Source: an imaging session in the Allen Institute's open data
# A still picture, a restless cortex: surges and a 3.6 Hz rhythm in mouse visual cortex

For 35 seconds a mouse faces a pattern of vertical stripes, and nothing on the screen changes. One might expect its visual cortex to respond once and then fall quiet, and many neurons did. But about 150 flared up together, went dark, and flared again every few seconds, until the stripes turned and another group took over. Many flares came with a shuffle of the feet and a lick. In the lulls, the column of cortex often beat in unison, between three and four times a second.

This session shows two things being set separately. The picture determined which cells kept firing. How strongly they fired went with the animal's movements and with the rhythm, and after the first two seconds it hardly depended on how long the picture had been there.

## The circuit and the experiment

Primary visual cortex receives the eye's signals through the thalamus. They arrive mainly in layer 4 and pass up to layers 2 and 3 and down to layer 5. The cortex also projects back to the thalamus, and both structures receive inputs that track arousal and movement.

The mouse, a male of six and a half months, carried the calcium indicator jGCaMP8s in neurons of all types, tethered to ribosomes to concentrate it in cell bodies. Excitatory and inhibitory cells were therefore recorded together and cannot be told apart. The Allen Institute imaged 3,699 neurons in a column 400 µm wide, at eight depths from 53 to 321 µm. Each depth was sampled 9.5 times a second. The depths were visited two at a time, so the column as a whole could be followed four times faster.

The mouse was at an early stage of learning to lick for water whenever a grating switched between vertical and horizontal. At this stage the grating stands still and has no gaps. Over one hour the mouse saw 349 gratings, each lasting 4.5 to 39 seconds; premature licks postponed the next change. Five minutes of blank grey came before and after, followed by a short repeated film.

For 28 minutes the mouse worked. It answered 93 of 132 changes (70%) with a median delay of 0.64 seconds, where its spontaneous licking would have scored about 18%. Then it quit abruptly and answered only 5 of the remaining 192. These counts leave out changes that brought free water. The mouse seldom ran during the task, but it often fidgeted on its wheel.

Activity below is given in standard deviations (SD) of each cell's own signal, smoothed over half a second, with zero as the cell's session average.

## The task has two categories, but the cortex has four ensembles

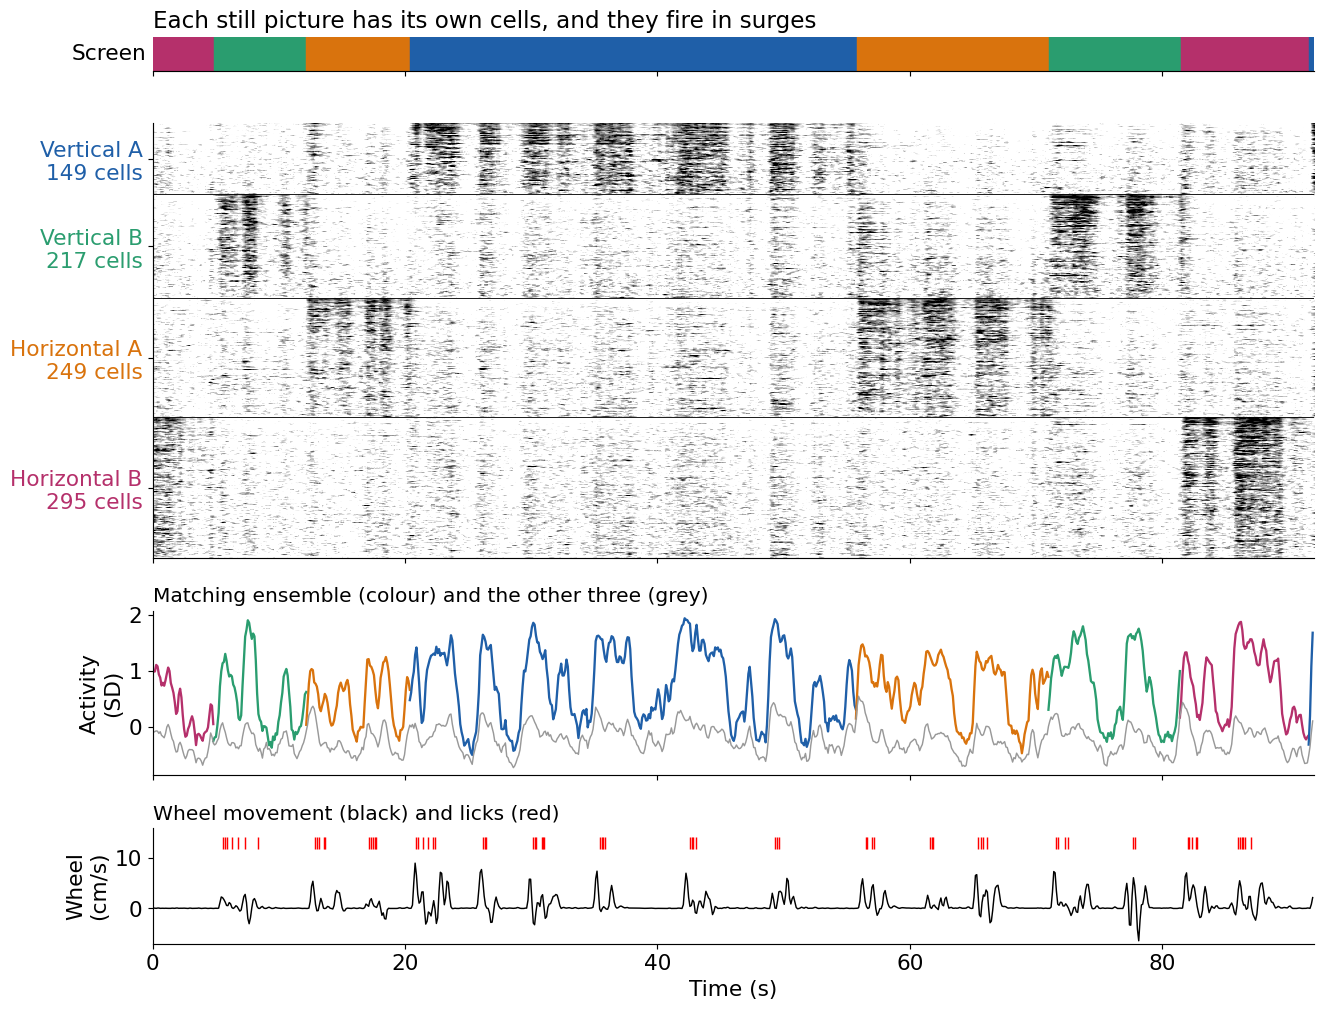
Each orientation came in two versions, rotated by 180 degrees from each other, which presumably swaps the places of the light and dark bars. The task treated the two versions alike. The cortex treated them as different pictures.

A quarter of the neurons, 910, kept up a stronger response to one grating than to each of the other three. With the order of the pictures shifted at random, at most three cells did so. They formed four ensembles of 149 to 295 cells, seen above during a particularly clear stretch. On presentations not used to pick its members, an ensemble stood at +0.56 SD for its own grating. It stood at −0.15 for the other version of the same orientation and −0.23 for the perpendicular gratings. Only 120 further cells (3%) favoured both versions of one orientation. Ensemble members made up 34% of cells at 202 µm and below, and 15% between 92 and 169 µm, although differences in signal quality may add to that gap.

This is how classical simple cells behave. Their receptive fields have separate zones for light and dark, so a bar that excites them in one position fails in the next. The sustained activity mostly described where the bars lay.

Half a second of population activity identified the grating 97% of the time on held-out trials. The mistakes were lopsided. Virtually none confused vertical with horizontal, and 186 of 194 confused the two vertical gratings. The wrong ensemble of a pair was the more active for 8% of the time with vertical bars, and for 1% with horizontal bars. Head-fixed mice are known to move their eyes mainly sideways, when they try to turn their heads (Meyer and colleagues, 2020). A sideways shift of one bar's width would turn one vertical grating into the other on the retina and leave horizontal bars much as they were. That explanation is an inference, because eye position was not available.

## The first burst fades, and what remains surges when the mouse stirs

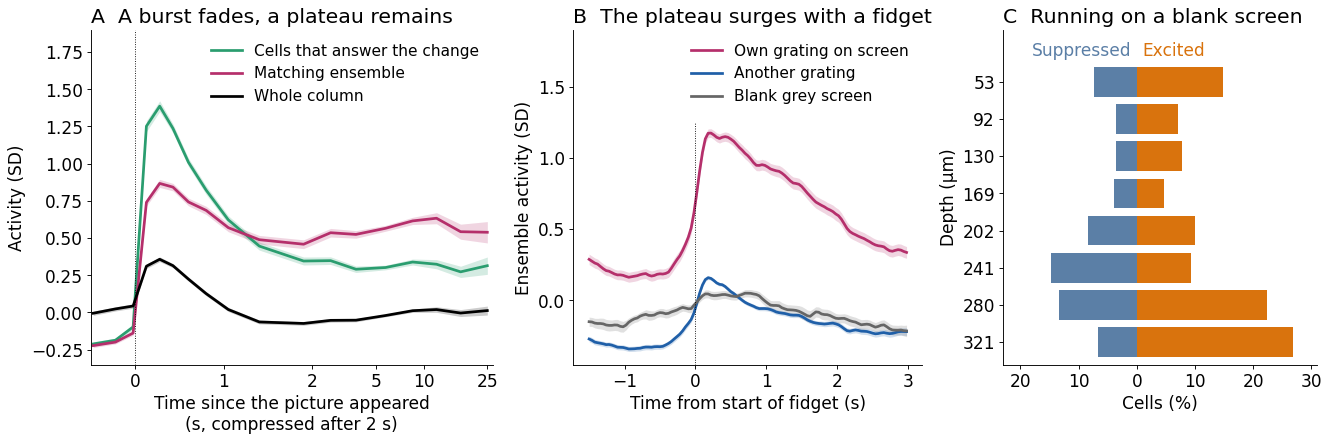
Much of the response to a new grating was brief (panel A). The cells that answered a change most reliably, nearly a quarter of the column, rose by 1.5 SD and lost almost two thirds of that within two seconds. The column's mean was back at baseline in about one second.

The ensembles, chosen for their lasting responses, lost about 30% and then tired no further. A convenient measure is the picture signal: the activity of the ensemble that matches the screen, minus that of the other three. In the 19 presentations longer than 20 seconds, it was 0.70 SD two to four seconds after onset and 0.69 SD after 18 seconds. It held up even when the wheel was motionless.

That flat average hides large swings. The picture signal surged about 12 times a minute while the mouse worked, and commonly ranged from 0.3 to 1.3 SD. Members in the upper and lower parts of the column rose and fell together, with a correlation of 0.81 within presentations.

On 182 occasions the mouse began to move after at least 1.5 seconds of rest, well away from any change of picture. The matching ensemble then rose by 0.91 SD (panel B). The same cells rose by only 0.14 SD in 26 similar movements before a blank screen. If a different grating was showing they rose by 0.40 SD, but from a lower start, and reached about the same level as on the blank screen. The picture signal nearly doubled, from 0.55 to 1.06 SD, and it grew in 93% of fidgets. The rise began about 0.2 seconds before the wheel turned, peaked 0.2 seconds after, and had halved by 1.7 seconds.

Licking was not needed, since 61 fidgets without a lick gave the same rise (0.88 SD). Mechanical shaking of the brain would not single out whichever cells matched the screen. Nor was stray light from nearby tissue the source. With all the surrounding glow subtracted, a deliberately harsh correction, the rises were 0.73 SD with the cells' own grating, 0.22 with another and 0.09 with none.

The effect of a fidget therefore depended on what the cells were already receiving. Other work agrees: running boosts excitatory cells in visual cortex during stimulation and does little to them in darkness (Pakan and colleagues, 2016). Here a shuffle of a few centimetres per second was enough.

Two mechanisms could produce this. A burst of arousal could raise the gain of thalamus and cortex. Or the eyes could jiggle with the body and refresh the image on the retina. Large eye movements fit poorly, because they should recruit the ensemble for the other version of the grating, and it rose hardly more than the perpendicular ones (0.41 against 0.39 SD). Small eye movements remain plausible, because surges were larger for vertical bars than for horizontal ones (1.11 against 0.71 SD).

Moving the feet cannot be the whole cause. While the mouse worked, 78% of surges coincided with wheel movement, but 62% would have by chance. After it quit, surges continued at about 14 a minute, and only 22% coincided, against 16% by chance. Arousal, or movements that the wheel cannot detect, may supply the rest.

Surges also preceded mistaken licks, by about 0.4 seconds. The mouse might have taken its own surge for a change on the screen. But the wheel began to move at least as early, so the surge may just belong to the act of responding.

## Running on a blank screen pushes a minority of cells up or down

The only sustained running came during the final grey period, about two minutes at an average of 19 cm/s. It barely changed the column's mean activity (+0.04 SD). Individual cells did change: 12% rose by more than half an SD and 7% fell by as much, against 1 to 2% each by chance. Excited cells made up a quarter of the two deepest planes, compared with 8% between 92 and 241 µm and 15% in the sparse top plane (panel C). Each cell's change resembled its change during movement in the first grey period, an hour earlier (correlation 0.60).

Fidgets in front of a grating acted more broadly. They raised 42% of cells by more than half an SD, or 20% after the harsh correction, and lowered almost none. A cell's response to running said little about its response to fidgets (correlation 0.17). Even the cells that running suppressed rose by 0.43 SD in a fidget.

Movement thus seems to reach this column in two ways. One pushes a minority of cells up or down without any pattern on the screen, perhaps through direct motor or neuromodulatory input. The other lifts many cells, above all those that the picture drives. The routes are a guess, and the comparison involves different kinds of movement as well as different screens.

## Between surges, the column beats at 3.6 Hz

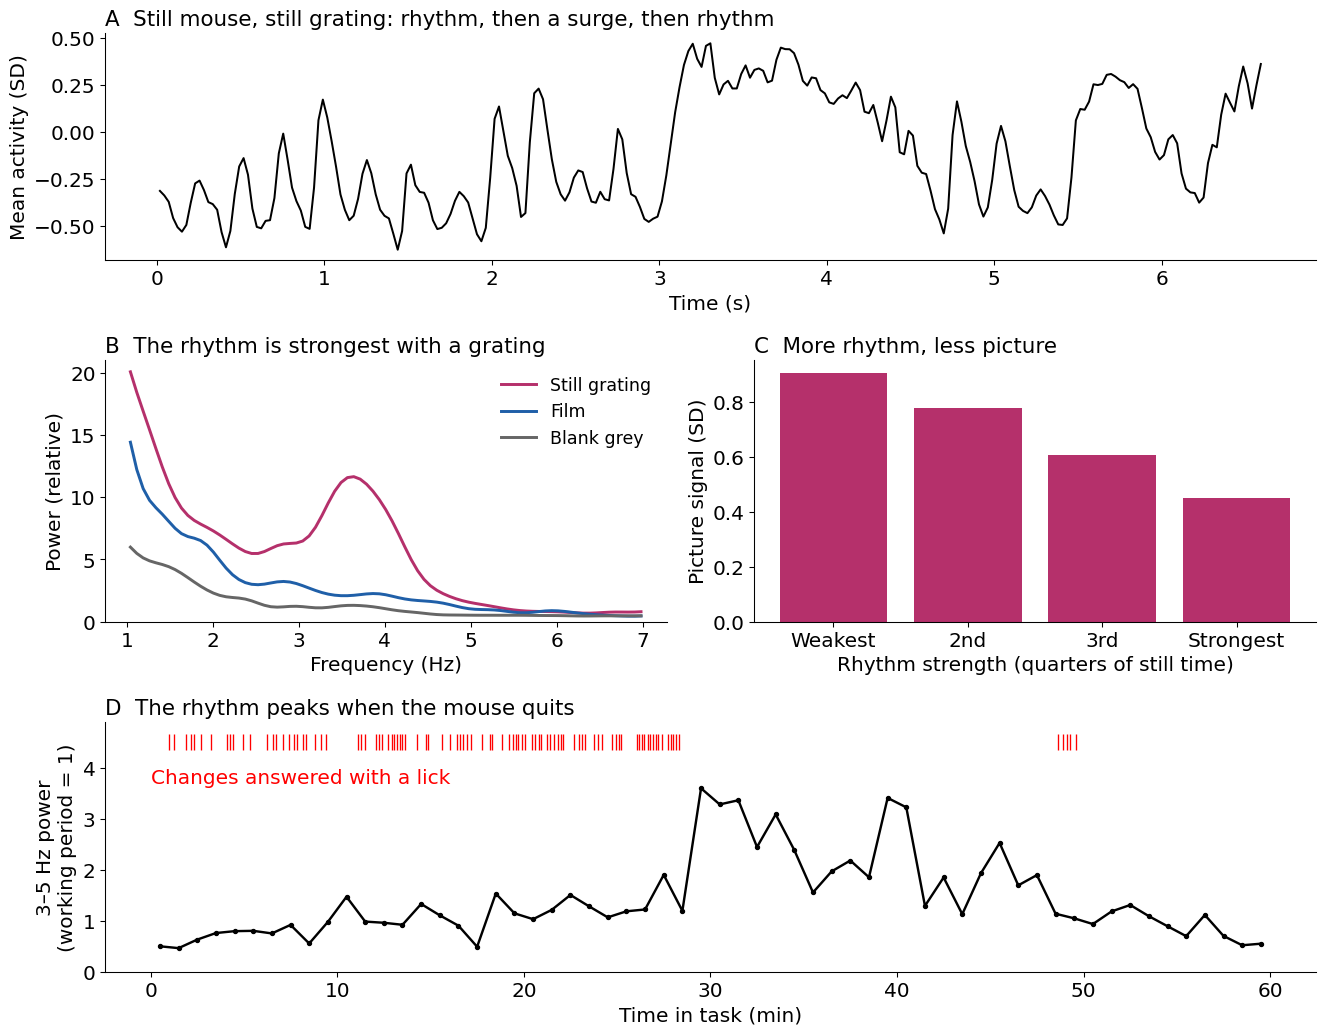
When the mouse sat still before a grating, the population often broke into runs of regular pulses about 280 milliseconds apart. The pulses rose from a low floor and gave way to a plateau when a surge arrived (panel A).

Both stillness and the picture favoured the rhythm. Its power, measured between 3 and 5 Hz, fell to about a quarter during movement. In the motionless mouse it was seven times greater with a grating than with blank grey, and 3.5 times greater than with the film (panel B). Part of that contrast reflects when the grey periods fell. Compared only with the neighbouring minutes of the task, the grating's advantage over grey was twofold to fivefold.

The rhythm was weak in single cells but detectable in 87% of them, or 53% after the harsh correction, and virtually all of these peaked in the same half of the cycle. Breathing can shake the brain at similar rates, but shaking should brighten some cells and dim others. It also has no obvious reason to depend on the screen.

The rhythm and the picture signal traded off (panel C). Across periods of stillness, the picture signal was 0.91 SD in the quarter with the weakest rhythm and 0.45 SD in the quarter with the strongest. The correlation was −0.50, while time-shifted comparisons never went beyond −0.17, and it also held within single presentations. The picture was weakened without being lost: the population still identified the grating 96% of the time when the rhythm was strong.

Electrical recordings have described a 3 to 5 Hz oscillation in mouse visual cortex that is evoked by visual stimuli and reduces neurons' responsiveness (Einstein and colleagues, 2017). It has been tied to the loop between thalamus and cortex and likened to the human alpha rhythm (Nestvogel and McCormick, 2022). This is very probably the same phenomenon. A plausible mechanism is that steady visual drive, at low arousal, tips the loop into alternating bursts and silences. Arousal would restore continuous firing, and that would appear as a surge.

## One depth hears first

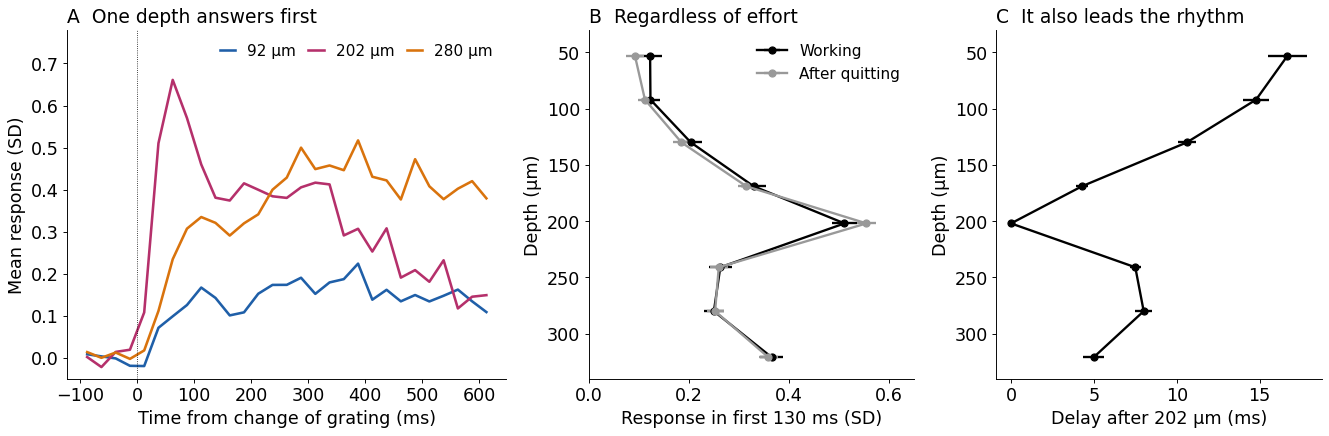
The cells at 202 µm stood apart. After a change of grating they gave a sharp volley that peaked at about 60 milliseconds (panel A). It reached half height some 20 to 25 milliseconds before the first rise at 92 or 280 µm. Those two depths went on building until 300 to 400 milliseconds. The differences between depths are more trustworthy than the absolute times.

Over the first 130 milliseconds, the response was 0.54 SD at 202 µm, against 0.12 at 92 µm and 0.25 at 280 µm (panel B). A second, smaller maximum of 0.36 appeared at 321 µm. The same profile held for all four gratings and survived the harsh correction.

The spontaneous rhythm followed nearly the same order (panel C). On average, pulses appeared first at 202 µm, 4 milliseconds later at 169 µm, 11 later at 130 µm and 15 to 17 later in the top two planes. The deeper planes trailed by 5 to 8 milliseconds. Rhythmic pulses thus seem to enter the column where visual signals do, as expected if the thalamus delivers them. Faster calcium handling in the cells at 202 µm could, however, mimic part of their lead in both measurements.

The surprise is the depth. These cells behave like layer 4, yet 200 µm would usually be assigned to layers 2 and 3. Cell bodies also grew larger and sparser below 241 µm, from 10.4 µm across to 12.6 µm in the deepest plane, as they do on entering layer 5. My guess is that the cortex was compressed under the window, or that the nominal depths understate the true ones. If so, the cells most often excited by running lie in layer 5. No anatomy was available to check this.

## The mouse quit, but its cortex kept seeing

Within about a minute of the mouse's last regular answer, the rhythm jumped (panel D of the rhythm figure). Its power was 2.5 times higher in the five minutes after quitting than in the five before, or 1.7 times if only motionless periods are compared. The picture signal dipped from 0.76 to 0.57 SD, but only from 0.56 to 0.50 in motionless periods.

It would be natural to conclude that the mouse stopped because its visual cortex went offline. The rest of the session argues against that. The first volley at 202 µm was 0.51 SD for changes the mouse answered, 0.49 for those it missed while working, and 0.56 for those it ignored after quitting. The population identified the grating 97% of the time before quitting and 96% afterwards. By the last five minutes the rhythm had subsided and the picture signal had recovered to 0.82 SD, yet the mouse still did not respond.

Answered changes did carry a stronger picture signal later on, between 0.3 and 0.9 seconds: 0.76 SD, against 0.57 after quitting. But that is when the mouse moved to lick, and movement without any change of picture brings a larger boost than this. The failure to respond probably arose beyond this patch of cortex, perhaps from satiety. The rhythm may mark a spell of drowsiness that came with it.

## Partners are scattered through the column

The four ensembles were almost perfectly intermingled. Two members less than 50 µm apart across the cortex belonged to the same ensemble 27% of the time, against 26% for any two members.

Shared fluctuations were broad too. With each grating's average effect removed, the correlation between two cells in one plane fell only from 0.094 at 20 to 50 µm apart to 0.076 beyond 300 µm. It fell from 0.079 between adjacent planes to 0.055 between planes more than 200 µm apart. The harsh correction cut these values to about a third and kept the gentle slopes. In the motionless mouse, correlations across planes were four times larger with a grating than with grey (0.067 against 0.017), as expected if a common gain, or a moving eye, acts on a steady picture.

A faint trace of the ensembles existed before the day's first grating. On the grey screen, cells in different planes that would later join the same ensemble correlated at 0.021. Cells destined for the two opposite versions of one orientation correlated at 0.014. The difference is small, but it exceeded all 200 shuffles. Neurons with similar responses are known to connect preferentially, within and across layers (Ding and colleagues, 2025). Such wiring, or shared thalamic input, could supply the fixed groups that surge together.

All of this comes from one column in one mouse on one day, so it cannot show what training has changed. It does suggest a problem that the learner faces at this stage. The overall activity of the column rose as high when the mouse shuffled its feet as when the stripes turned. A downstream circuit that merely listened for more activity would often be fooled. The dependable sign of a change was that a different set of cells had taken over.

